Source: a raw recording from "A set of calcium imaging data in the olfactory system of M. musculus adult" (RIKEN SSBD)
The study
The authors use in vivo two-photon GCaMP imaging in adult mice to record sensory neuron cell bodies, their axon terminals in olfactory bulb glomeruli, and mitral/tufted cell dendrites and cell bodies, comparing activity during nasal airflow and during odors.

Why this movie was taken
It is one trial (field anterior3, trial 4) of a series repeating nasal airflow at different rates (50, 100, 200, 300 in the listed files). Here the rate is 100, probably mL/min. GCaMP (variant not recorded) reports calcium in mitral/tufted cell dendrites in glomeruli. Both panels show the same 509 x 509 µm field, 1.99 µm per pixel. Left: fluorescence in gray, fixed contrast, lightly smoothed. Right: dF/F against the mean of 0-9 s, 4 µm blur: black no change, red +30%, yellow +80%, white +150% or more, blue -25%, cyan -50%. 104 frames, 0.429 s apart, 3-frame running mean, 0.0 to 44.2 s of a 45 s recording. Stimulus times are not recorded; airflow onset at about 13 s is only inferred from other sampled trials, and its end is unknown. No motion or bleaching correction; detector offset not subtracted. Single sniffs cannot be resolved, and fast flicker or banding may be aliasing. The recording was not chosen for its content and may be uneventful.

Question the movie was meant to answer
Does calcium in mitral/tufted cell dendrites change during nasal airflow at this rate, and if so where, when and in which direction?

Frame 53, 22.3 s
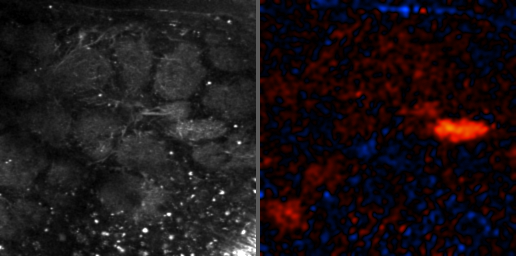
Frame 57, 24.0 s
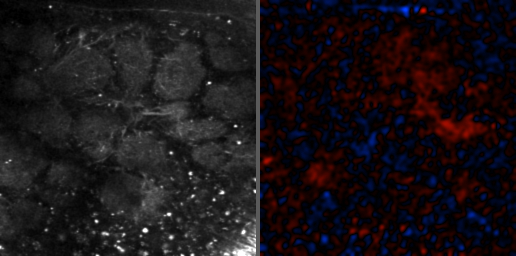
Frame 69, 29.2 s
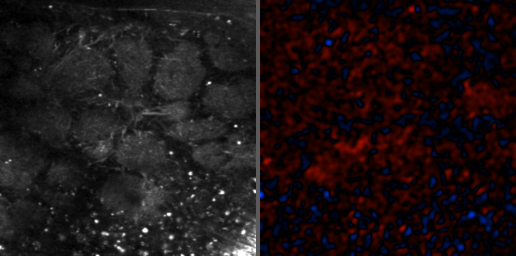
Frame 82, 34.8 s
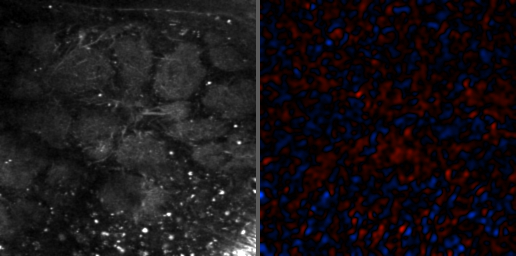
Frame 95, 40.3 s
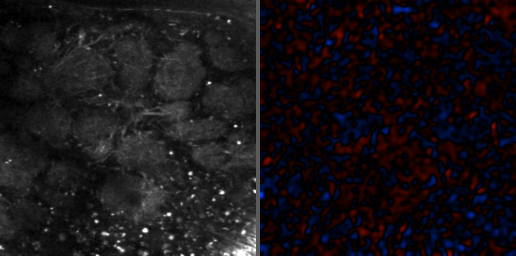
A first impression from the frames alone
Glomeruli that are active after airflow are mainly those weakly driven during it. Frames: late rises of roughly 5-15% appear in the small lower-left glomerulus (about 24-28 s), the narrow upper central one (about 27.5 s), a right-edge one (about 28.8 s, again near 34-35 and 37.8 s) and the central one (about 30 s, again later). At 13.7-14.2 s these were among the weak or intermediate responders, beside much stronger neighbours. The leading pair and the strong left-side glomeruli show no clear late rise in this period. Inference: weak responders may have been held down by lateral inhibition and rebounded, or strong ones may be depressed afterward. The notes report that the lower-left and central rises recur in most other trials, while the right-edge one does not.

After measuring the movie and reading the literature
One glomerulus brightens again after nasal airflow ends
In one imaged field of a mouse olfactory bulb, one of 20 outlined glomeruli, which reacted only modestly to air flowing through the nose, brightened again in the seconds around and after the flow apparently stopped in six of six trials; three others did so more weakly, and why is unknown.

What cannot be settled here comes first. Airflow duration did not vary, stimulus times, breathing and odor were not recorded, and no sensory-axon or drug movie was available. Cause and true offset locking are therefore untested.

When air starts at about 13 s, almost every glomerulus in the field brightens. The strong ones fall together at 23-24 s in the 100, 200 and 300 trials, most simply because airflow ended.

One late rise is secure. The small lower-left glomerulus P is 7-14% above baseline from 26.5 to 38 s in six of six trials, exceeds its surround in six of six, and ranks first of 20 regions in six of six held-out tests. Its 5 s means reach 12-23%, against at most 3% before airflow. At 200 and 300 it returns to baseline at about 24.5 s and then climbs, so there it is not slow decay. In 100_4, however, it begins to climb before 23.7 s, and in 100_2 it is only a gentle hump.

The central glomerulus M climbs clearly from its trough in six of six trials, but part of that is shared with its surround (five of six after subtraction, p 0.05). D and B are slightly raised in six of six, not always as a distinct rise. The right-edge glomerulus was a single-trial event.

Are these the weakly driven glomeruli? Partly. Onset peak and late level are negatively related (rho -0.58, p 0.007), robust to detector offset. But the relation is weak in 100_1 and 300_2, loses significance without the four named regions, and is -0.14 on an ROI-free grid. The two weakest regions do not stay above baseline, although they too climb from a trough, more than before airflow in most trials. A small recovery is thus more widespread than the named glomeruli, which favors some release from suppression.

Release fits M, which dips during low-rate airflow. It fits P poorly: P stays above baseline during airflow, shows no clear scaling with rate, and in-flow level does not predict the late level. Depression afterwards appears in one strong glomerulus, L, deepening with rate, but its surround darkens too and equally strong ones do not follow.

OFF responses to odor are known in juxtaglomerular neurons (PMC3578271). I found no report of a delayed M/T response after nasal airflow, but the probable source paper could not be read. This is one field and probably one animal. Varying airflow duration and imaging the sensory axons would decide most of it.

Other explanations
1. Release from lateral inhibition (about 30% as a main contributor; overlaps the above). For: M is below baseline late in airflow at 50-100 (-1 to -6%) and climbs 10-18 points afterwards; weak T and U also climb from a trough, while strong E and H climb only 0-4 and 4-10, mostly no more than before airflow or little more. Against: P is above baseline during airflow; in-flow level does not predict the late level in 50/100 trials (mean rho -0.14, p 0.56); P shows no clear scaling with rate (rho 0.33, p 0.52, n = 6); latency is seconds. GABA block cannot be run here.

2. Depression of strong glomeruli afterwards (about 15% as a general rule). For: L falls from +1.4% at 50 to -15.7% at 300 (rho -0.94, p 0.005, n = 6). Against: its surround falls too (-6.1% at 300), leaving -9.6%, p 0.09 over trials, so part is shared darkening; the strong H, O and I stay near 0.

3. Residual or ambient odor, resumed breathing or mucosal recovery acting on particular receptors (about 25%). Nothing direct for or against.

4. Spontaneous activity unrelated to airflow (about 5%). Against: 6/6 timing in P and quiet baseline.

5. Diffuse brightening, motion or out-of-focus light: under 5% as the whole cause in P; a substantial part in M, T and U.

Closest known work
Nearest opened: PMC3578271 (Homma 2013; passages): juxtaglomerular neurons with OFF responses to odor, tied to offset by varying duration. Same: a rise after stimulus end in a subset. Differs: juxtaglomerular neurons, odor rather than airflow, offset actually tested. Left as new: a seconds-late rise after airflow in M/T dendrites of one glomerulus (weaker in up to three more), with offset locking untested.

PMC13116878 (Fink 2026; opened passages): glomerulus-specific basal activity partly driven by airflow; cites Iwata 2017. The passages read describe no response after airflow stops.

PMC8059884 (2021; opened passages): prolonged glutamate onto M/T dendrites decaying slowly after odor offset; no second delayed rise in the passages read.

PMC11908152 (2025; opened passages): excitation scales with suppression across M/T glomeruli; relates to the inhibition rival.

PMC5960692 (Drosophila; abstract only): odor-specific post-stimulus responses.

PMC3027679 and PMC5719977: opened, no match for the offset/rebound words.

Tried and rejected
Could the processing have made it? The 3-frame mean smears events by about 0.4 s, far less than the rise; 8-bit gamma display and smoothing cannot confine a rise to one outline; the undocumented detector offset changes rank order only slightly (rho -0.50 to -0.58). No z projection is stated; a single plane leaves out-of-focus light, which matters for M. I used all 104 frames of each movie, not excerpts. Choice of regions after looking: P survives held-out selection 6/6. Motion under 0.5 px within a movie. Clipping at most 4% in the brightest region.

Rejected: slow decay as the account of P in 200_2 and 300_2; G as a repeatable responder; a general weak-responder rule.

Tests that failed or went against the reading: M after surround subtraction in 300_2; distinct rises in D (50_2) and B (300_2); P rising early in 100_4; T and U climbing from a trough; L's dip partly shared with its surround; prediction of the late level from in-flow level; grid correlation.

